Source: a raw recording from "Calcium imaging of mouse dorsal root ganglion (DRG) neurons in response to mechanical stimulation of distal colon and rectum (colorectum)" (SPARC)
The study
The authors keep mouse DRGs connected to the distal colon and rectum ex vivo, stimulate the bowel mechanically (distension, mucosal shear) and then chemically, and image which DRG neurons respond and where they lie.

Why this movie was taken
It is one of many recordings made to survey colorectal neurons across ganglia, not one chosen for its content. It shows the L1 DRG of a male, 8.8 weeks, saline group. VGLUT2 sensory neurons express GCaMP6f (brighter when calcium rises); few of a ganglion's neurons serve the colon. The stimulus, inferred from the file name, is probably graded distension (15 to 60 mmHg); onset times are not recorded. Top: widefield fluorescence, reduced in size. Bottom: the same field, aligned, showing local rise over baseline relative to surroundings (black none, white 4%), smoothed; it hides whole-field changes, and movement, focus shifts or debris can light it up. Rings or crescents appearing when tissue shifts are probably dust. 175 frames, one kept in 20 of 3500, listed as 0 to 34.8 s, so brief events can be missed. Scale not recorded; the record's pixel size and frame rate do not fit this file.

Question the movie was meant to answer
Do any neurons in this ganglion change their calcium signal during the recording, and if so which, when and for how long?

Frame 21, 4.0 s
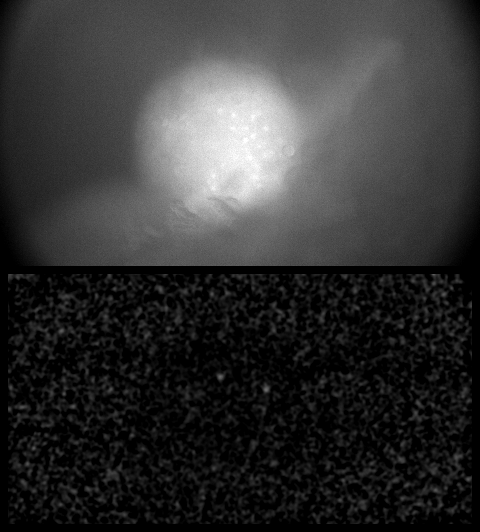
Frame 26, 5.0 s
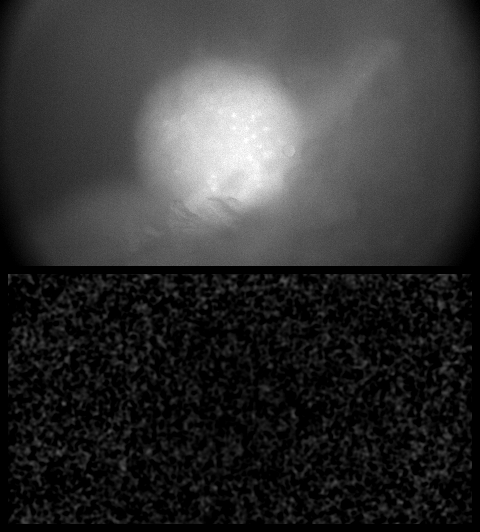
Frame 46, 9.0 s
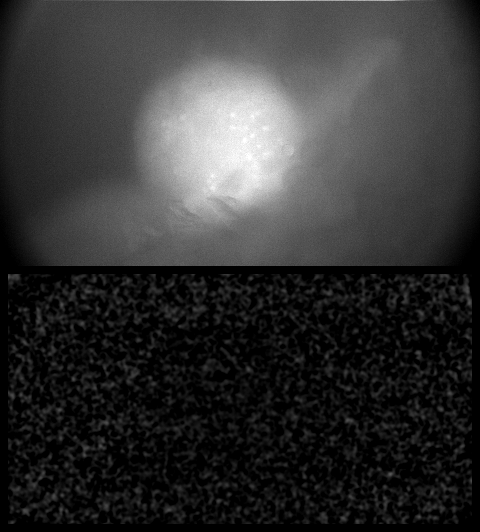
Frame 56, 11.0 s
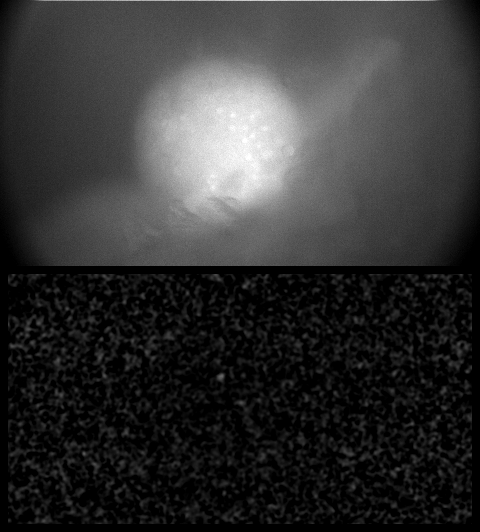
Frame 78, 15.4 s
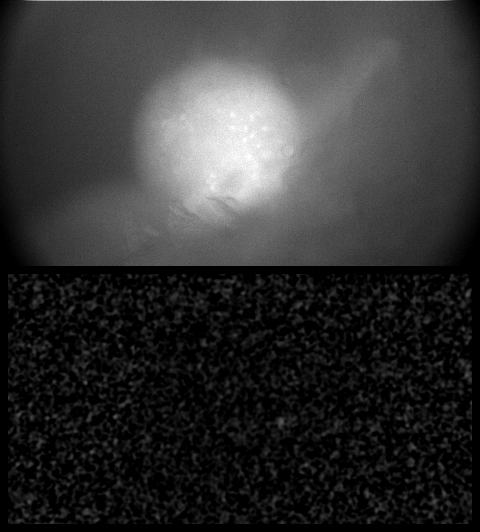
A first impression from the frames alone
The upper-middle neuron may be a slow, phase-locked follower of the stimulus cycle, not a spontaneous firer. My notes called this cell possibly spontaneous because it is active across releases. Set against the tissue shifts, its onsets look orderly. Visible pulls come at about 6.4, 14.8 and 23.2 s, 8.4 s apart. Releases at 4.2, 12.6, 21.1 and 29.6 s keep the same spacing, which places an unseen first pull near -2 s (inference). The neuron's onsets at about 2.8, 10.8 and 18.4 s then fall roughly 4.8, 4.4 and 3.6 s after successive pulls. At the fourth pull it is already raised, drops to about half at 24.2 s and peaks near 26.0 to 26.4 s, about 3 s after the pull. A consistent late phase that shortens as steps grow suggests a drive that builds during the hold, such as slow wall tension, an evoked contraction or a chemical released from stretched mucosa, rather than direct gating by stretch. Three onsets cannot exclude an intrinsic rhythm of about 8 s.

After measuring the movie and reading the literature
Late responses at three of four stretch steps
One neuron in a mouse sensory ganglion brightens about 4 to 5 seconds after three of four presumed bowel-stretch steps, but the fourth step breaks the pattern and no repeat of this cell exists, so irregular ongoing firing explains it at least as well as a delayed response to stretch.

What cannot be tested comes first. No movie repeats distension on this cell in this plane, no pressure log exists, and nothing blocks bowel contraction. The claim concerns one cell of seven active cells, at three of four presumed steps, in one movie.

The neuron and the tissue steps are real. The ganglion is pulled at 6.3, 14.7 and 23.2 s and returns at 12.6, 21.0 and 29.6 s, in stages that grow. This fits the paper's four pressure steps, though holds measure 6.3 listed seconds against a stated 5, so the time axis or protocol is uncertain. The first pull is inferred, because the movie starts part-way through a hold. Re-extracted from the raw panel, the cell rises by up to 5.4% against a control SD of 0.48%. The changing spot is compact and stable, and misalignment cannot produce it. One frame in 20 was kept, so single spikes may be lost, but bouts of seconds are not created by that thinning; the smoothed lower panel was not used for the measurements.

Onsets at about 2.4, 10.8 and 18.6 s fall 4.5, 4.5 and 3.9 s after a pull. Three random phases would agree this well 1.5% of the time, and the first three cycles repeat with p = 0.03, both without correction. The fourth step goes against the claim: the cell is already active, dips, peaks at 26 s and stops before the release. With all four cycles the repeat vanishes (p = 0.44), in a test that detects 83-100% of synthetic locked bouts. The three full cycles likewise fail (p = 0.68), and 8.4 s is not the best folding period. Shortening latency depends on threshold. Other cells show no common latency.

In the same-plane shear run the site is silent, while three of the other six cells fire. Its resting spot is also missing there, the only one lost of 13, although overall sharpness is similar. Calcium was therefore probably raised throughout the distension run (inference). This fits ongoing firing, and equally an activity state that depends on distension. It argues against a permanent 8 s rhythm.

The nearest opened paper, PMC7991386, classifies cells by pressure and shear and gives no step latency in the text read. I put irregular ongoing activity at about 50% and a delayed distension drive at about 35%. What remains is a timing coincidence in one cell, worth checking in all 3500 frames with a pressure record.

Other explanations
1) Delayed distension-related drive (wall tension, contraction, mediator): about 35%. For: 3 of 4 steps; first three cycles p = 0.03; silent and dark without distension; the 2021 Krebs recipe lists no nifedipine, so contraction is possible. Against: step 4 has no matching onset and the cell stops before release; bouts outlast the release twice; weak early and late events. A cell already active at step 4 could hide an onset (inference). Other cells do not share a latency: at 1.5%, 'right' 5.5 and 5.3 s at 2 of 4 steps, R1 2.7 and 8.1 s, R2 2.7 s, low2 6.7 s; 'right' starts about 2.6 s after one pull in the second distension movie and also fires in shear. No mechanism was tested.
2) Intrinsic rhythm of about 8 s: about 7%. For: intervals 8.4 and 7.8 s. Against: no fourth bout on time; silent for 35 s in shear.
3) Direct fast stretch gating: about 5%. Against: no rise at the visible pulls at 6.3 and 14.7 s; falls to baseline within about 1 s of the latter.
4) Motion, focus, dust, or processing artefact: about 3%. Against: seen in the raw panel after independent alignment; shift effect <=0.6% per px; correlation with displacement -0.22. The dip at 24.2-24.4 s follows a tissue jump and is the least secure part.

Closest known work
PMC7991386 (opened) is nearest: same preparation, indicator and stepped distension. It reports response classes and displacement; the passages read give no latency relative to a step and no ongoing or delayed class. Left as new: only the timing of one cell at 3 of 4 steps. PMC6513768 (opened): same group, lumbosacral ganglia, 5-s steps, 100 frames/s, bath with nifedipine; same classes, no delayed class in the passages read. PMC3791392 (opened at passages): mouse colon afferent endings imaged during stretch with nifedipine and hexamethonium; endings, not cell bodies, and no stepped pressure. PMC2789721 (found, not opened): review of purinergic mechanosensory transduction, a possible mediator route. That visceral afferents can fire irregularly without a stimulus is established knowledge, not tested here.

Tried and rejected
Motion and dust as source. Lock to all four steps: fails with a test shown able to detect it. First three cycles only: p = 0.03, kept as evidence for the rival but chosen after the fact. Shortening latency: threshold-dependent. Focus loss as reason for the dark site in shear: 12 of 13 spots retained, so unlikely. T13 alignment locked to sub-pixel shifts while debris streaks jump, so no timing is used. Tracking in the second distension movie jumps by <1 px from about 18 s, so its later step times are approximate; its step times also rest on the same cadence.

